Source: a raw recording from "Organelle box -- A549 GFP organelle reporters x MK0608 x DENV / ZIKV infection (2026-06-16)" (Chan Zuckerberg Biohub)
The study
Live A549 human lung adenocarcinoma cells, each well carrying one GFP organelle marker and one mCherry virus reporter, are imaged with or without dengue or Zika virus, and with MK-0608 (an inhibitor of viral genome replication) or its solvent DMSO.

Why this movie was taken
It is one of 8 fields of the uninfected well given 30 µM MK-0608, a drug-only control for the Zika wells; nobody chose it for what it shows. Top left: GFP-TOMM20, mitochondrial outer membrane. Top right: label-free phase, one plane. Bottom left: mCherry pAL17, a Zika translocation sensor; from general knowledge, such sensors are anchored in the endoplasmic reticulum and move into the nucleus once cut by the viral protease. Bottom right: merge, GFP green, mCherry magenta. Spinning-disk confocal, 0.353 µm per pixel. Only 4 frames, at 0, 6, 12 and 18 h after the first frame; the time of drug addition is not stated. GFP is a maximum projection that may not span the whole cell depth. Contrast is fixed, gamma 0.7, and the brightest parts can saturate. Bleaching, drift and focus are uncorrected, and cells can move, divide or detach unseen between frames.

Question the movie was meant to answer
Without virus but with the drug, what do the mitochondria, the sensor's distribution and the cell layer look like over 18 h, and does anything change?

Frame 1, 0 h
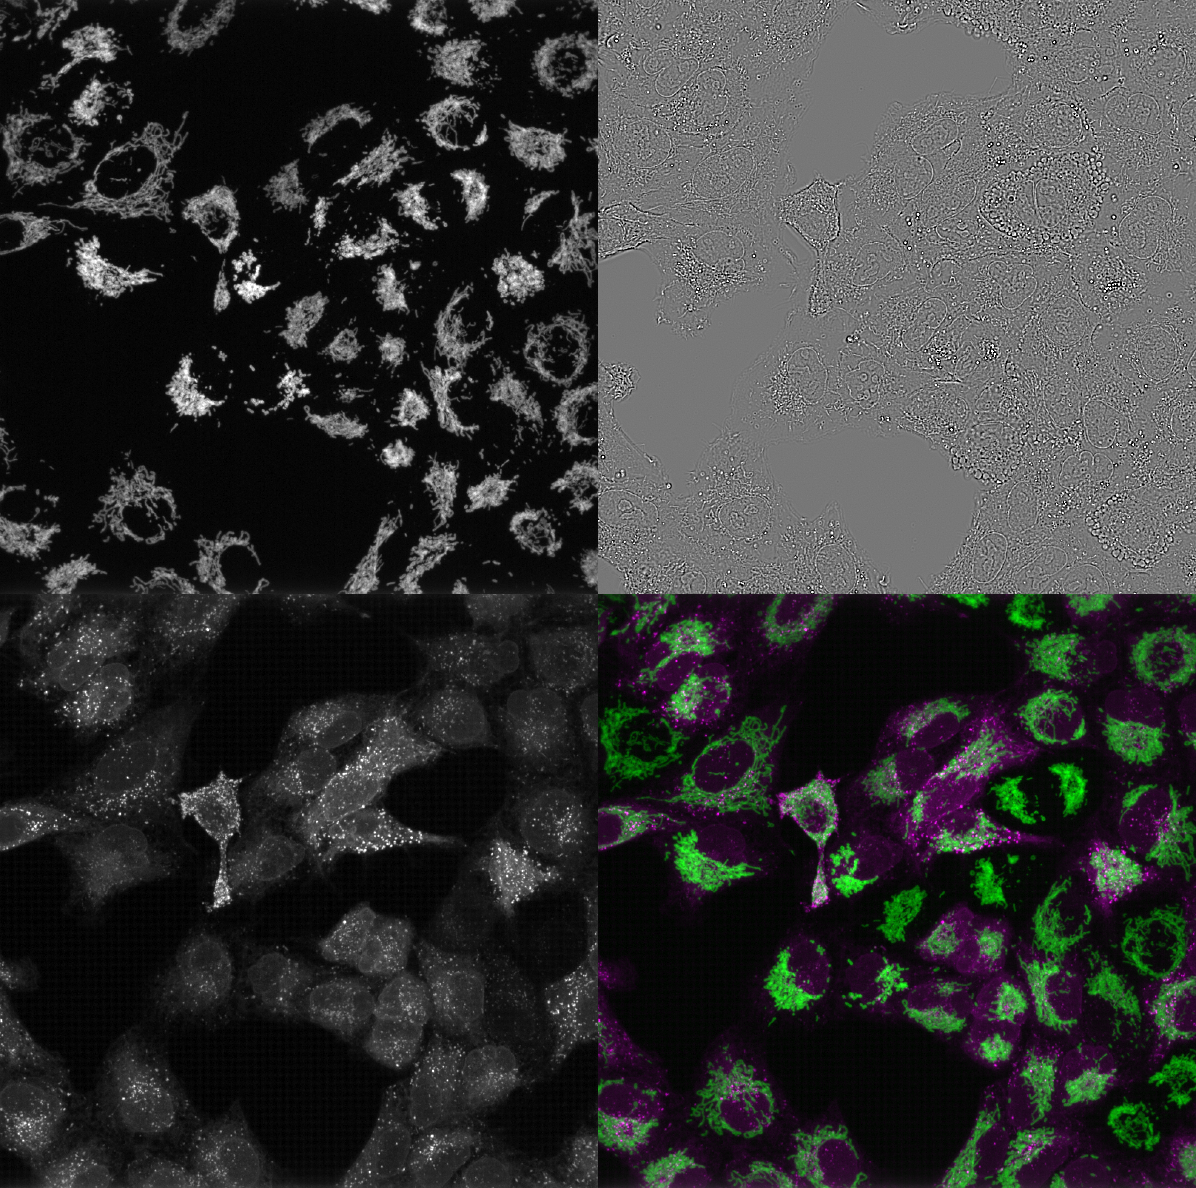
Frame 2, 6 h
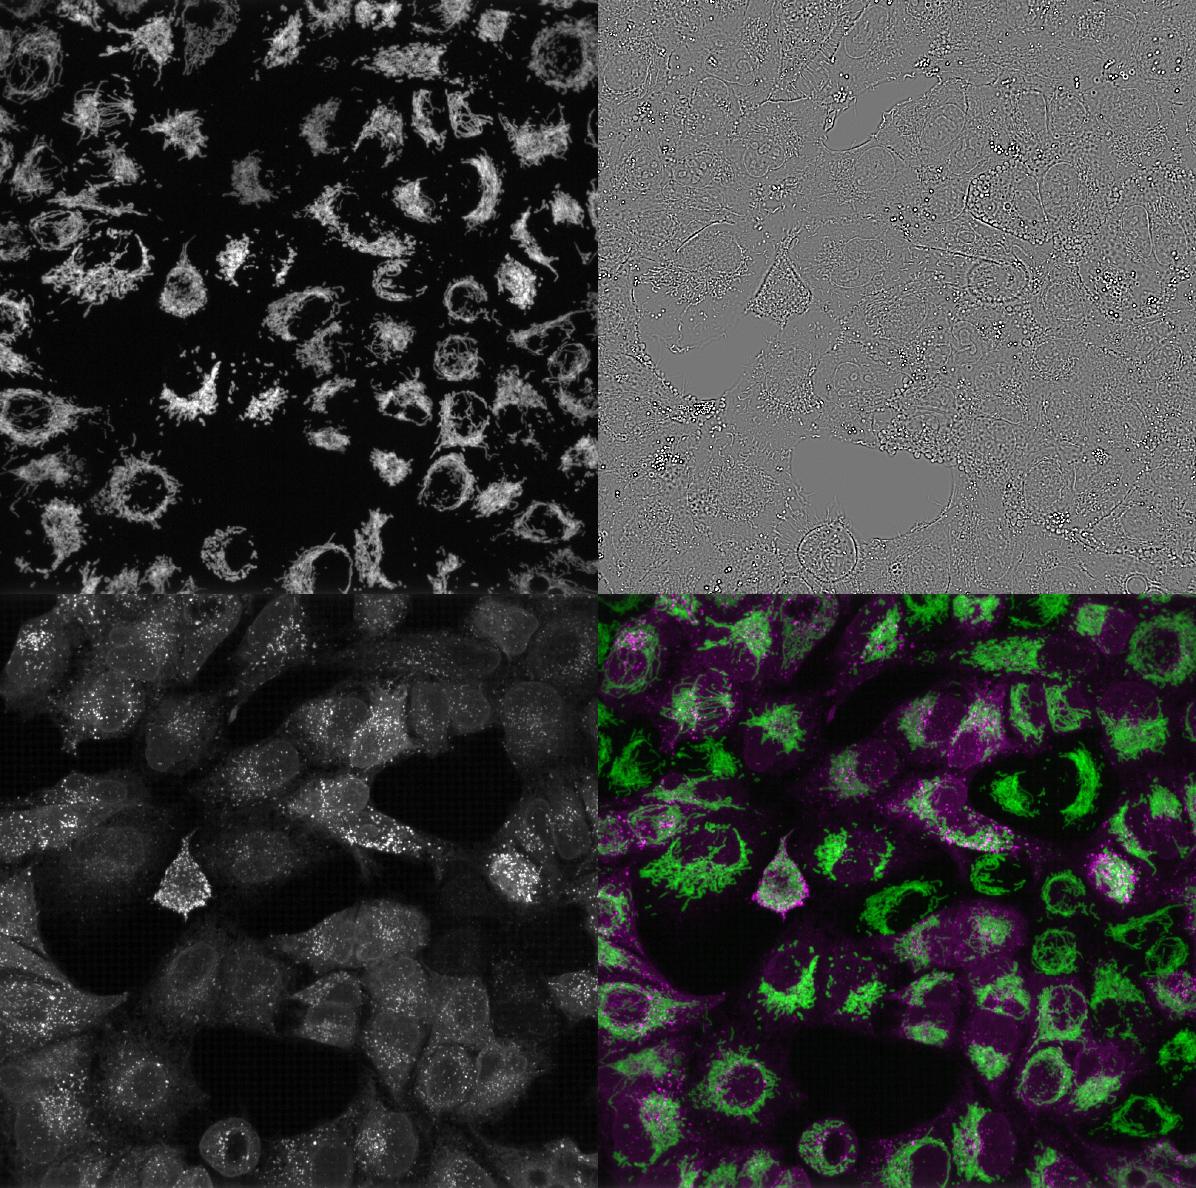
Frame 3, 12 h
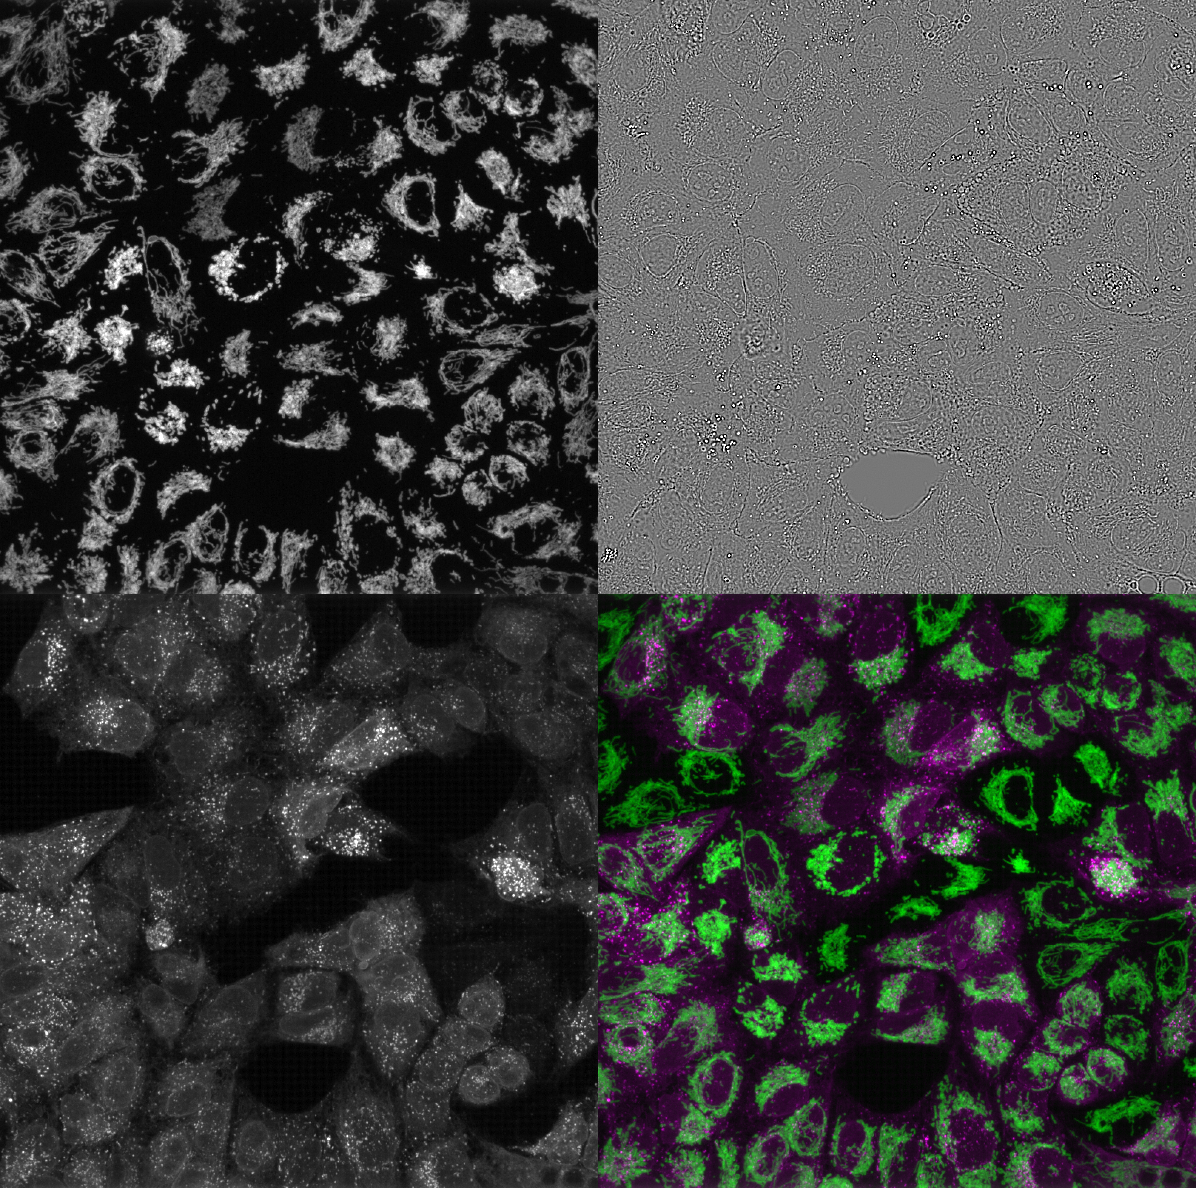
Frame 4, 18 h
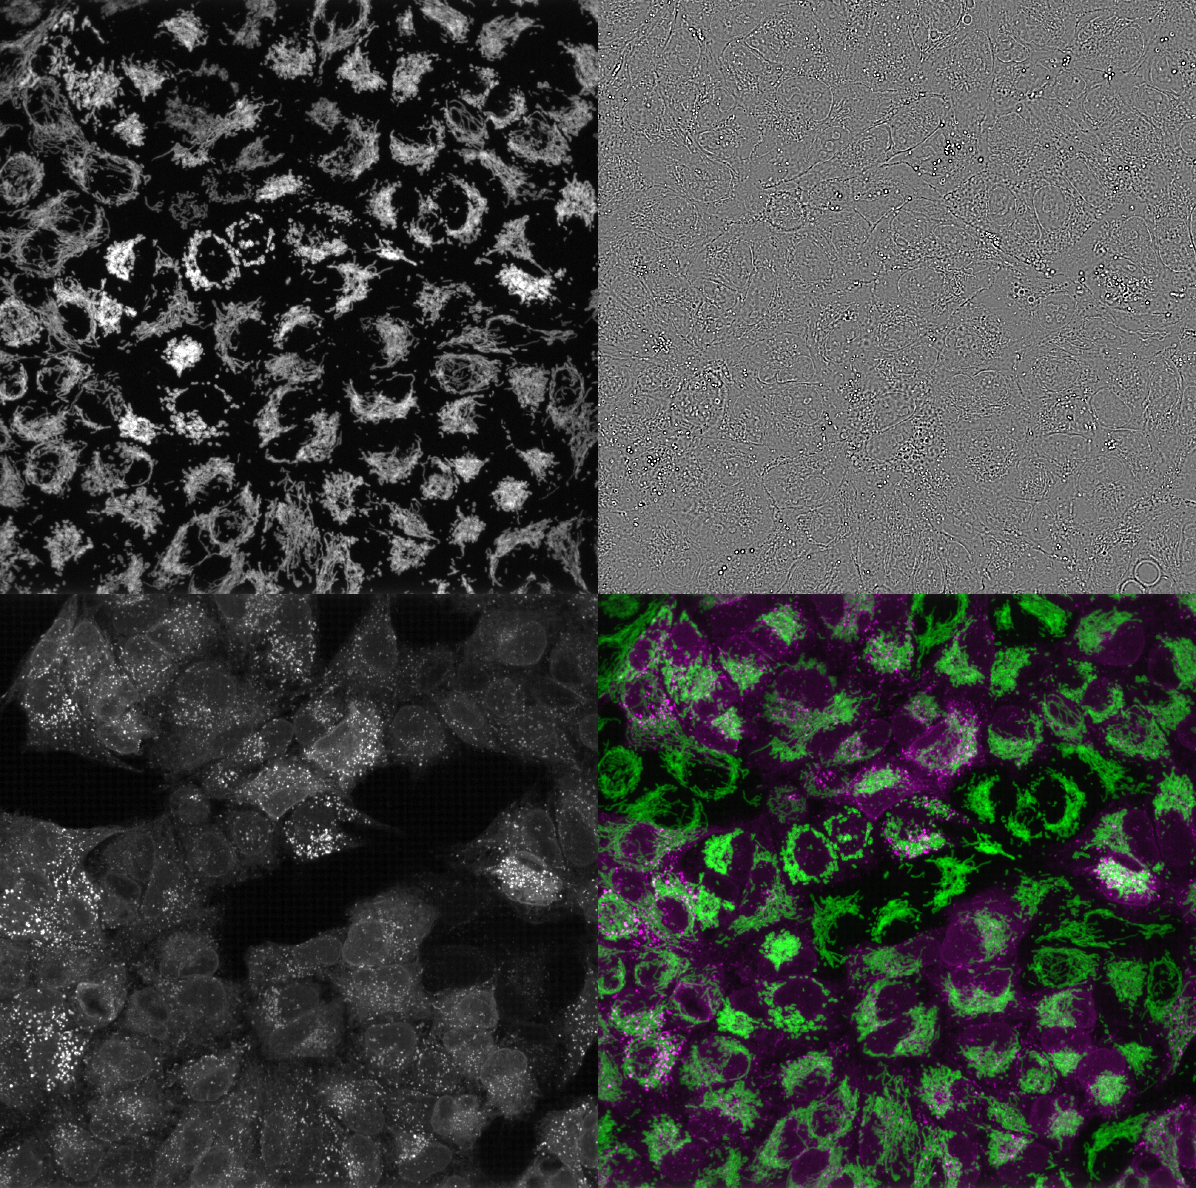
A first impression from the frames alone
A fragmented-mitochondria state that lasts at least 12 h and may be inherited through division. One cell holds bright, rounded, separate mitochondria at 0, 6 and 12 h. At 18 h two smaller rings of the same type lie side by side in its place. Mitochondria normally fuse and divide within minutes, so this is a stable cell state. If the two rings are daughters, the state outlasted division and the usual refusion after mitosis. High TOMM20 reporter load, low fusion capacity, loss of membrane potential or impaired mitochondrial gene expression could each maintain it. Six-hour gaps leave the lineage unproven, and similar rings in a solvent-only field argue against a drug-specific cause.

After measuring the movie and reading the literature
Broken-up mitochondria persist, probably through one division
One lung cancer cell (of three bright ones followed in this movie) kept unusually bright, short, thick mitochondria for 12 hours and was then most likely replaced by two daughters that look the same, although the division itself was not filmed and the cause is untested.

First, the limits. No frame shows a mitosis, the gaps are six hours, the raw stack is not available, and nothing here measures fusion or membrane potential. Division and continuity are inferred; the cause is untested.

What is seen: one cell in this uninfected, drug-treated field carries bright, short, thick mitochondria at 0, 6 and 12 h, most clearly bead-like at 12 h, and two smaller bead rings occupy its place at 18 h. All five of its measurements lie at or above the 75th percentile of mitochondrial width in the field; all six eye-chosen tubular controls lie below.

The lineage is better supported than the first reader allowed. Fitted nuclear area is 1963, 2824 and 2642 px, then 1492 plus 1357. Mitochondrial GFP is 535, 661, 881, then 670 plus 335. The dim neighbour persists separately and no bright cell seems to have supplied the second ring. I put division at about 90%. A second bright cell in the field probably divided between 6 and 12 h, and its pair still looks bead-like at 18 h; a third stayed undivided. By width, however, these are less clear: 4 of 6 and 2 of 4 measurements.

The drug is not required. In the one solvent-only field, two bright cells become about four similar ones, recognisable by their high sensor signal. This support is partial: 5 of 9 width measurements are high, only 1 of 3 at 12 h, and one frame is black. Bead cells exist by eye in the other four movies, where nothing was tracked.

Is reporter load the cause? The followed cells are bright, and width correlates with GFP in six of six movies (rho 0.28-0.39), still 0.16-0.30 at thin points only. But only 72 of 171 very bright regions are wide, 320 of 392 wide regions are not very bright, and total GFP does not correlate. Load is thus at most a modest contributor; an unmeasured difference in fusion or function is as likely or more so.

Projection could hide links, merge tubules and brighten thick objects, especially in the clumps at 0 and 6 h; it is unlikely to create the separated beads at 12 and 18 h. Two other shape metrics failed.

The record contains no such analysis. The nearest work opened describes mitochondria refusing after mitosis, with known exceptions in mutant or fate-committed cells; fusion-null lines also propagate fragmented mitochondria. What remains new is one or two probable lineages in an unmutated reporter line: a small case of a known kind.

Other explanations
1. A fusion, membrane-potential or mtDNA difference independent of the reporter: about 40%, untested. For: most wide regions are not the brightest (320 of 392); fusion-deficient lines propagate with fragmented mitochondria.
2. Incomplete refusion after a recent mitosis as the sole cause of the 18 h look: about 15%. Against: bead-like at 12 h in the undivided cell; both cells of the second pair still look so 6 h after first seen (1 pair). For: daughters are small; six-hour gaps.
3. Second ring migrated in: about 10%. Against: nuclear areas, GFP sum, and the dim neighbour above persists.
4. Drug effect: below 10% as a requirement. For: 2'-C-methyl-ATP terminates RNA made by the mitochondrial polymerase. Against: same appearance in one DMSO field; median width 3.38 versus 3.42 px at 18 h. One DMSO field cannot exclude a small effect.
5. Pre-death stress: below 5%; GFP and nuclei grow, then probable division.
6. Projection or display: separate beads with dark gaps are hard to create by projection, but a partial-depth maximum projection can hide links, merge overlapping tubules into thick ones, and make thick objects look bright. Gamma was inverted; saturation is 1.6-10% of focal mask pixels and up to 23% in one second-lineage ROI, which flattens peaks. Could explain part of the clumped look at 0 and 6 h and part of the brightness-width link; unlikely for the 12 and 18 h rings (about 5%).

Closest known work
Nearest: PMC8595210 (opened passages; review). Mitochondria fragment in mitosis and are hyperfused by the end of cytokinesis; fragmentation is retained afterwards in Bloom syndrome or BLM-depleted cells in G1 and in neuron-fated daughters. Same: fragmented after division. Differs: mutant or fate-committed cells; no mother already fragmented in interphase in the passages read. Left as new: one or two probable lineages in unmutated, uninfected A549 in which mother and daughters look alike.
PMC3001896 (opened): mitochondrial mass varies between cells and splits unevenly between daughters. Differs: mass, not form.
PMC11687706 (opened): Mfn1-, Mfn2- and Opa1-null fibroblast lines are fragmented yet grown as lines (double-null and Opa1-null slowly). Differs: knockouts, no lineage imaging.
PMC9707766 (opened passages): overexpressed mCherry-TOM20 moves to autolysosomes with ATP13A2; the passages do not report fragmentation by TOM20 alone.
PMC3499576 (opened passages): 2'-C-methyl ribonucleotides and mitochondrial RNA polymerase; bears on the drug rival.
PMC10240348, PMC5785974: search openings only.

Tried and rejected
Reporter load as the leading cause, my first draft's choice: downgraded after 72 of 171 bright regions were wide and 320 of 392 wide regions were not bright. Hessian blobness: no consistent relation with GFP or sensor and did not rank focal cells. Skeleton length: did not separate eye-chosen cells. Watershed splits ring cells, so named cells use hand ellipses, chosen by eye and not blinded. Sensor level as common factor: rejected, low in the main movie and high in the DMSO lineage. Ring cells at the top of the DMSO field were untrackable over the black frame. C5_2 has more wide regions (0.40 versus 0.24-0.28): one infected field, not pursued.

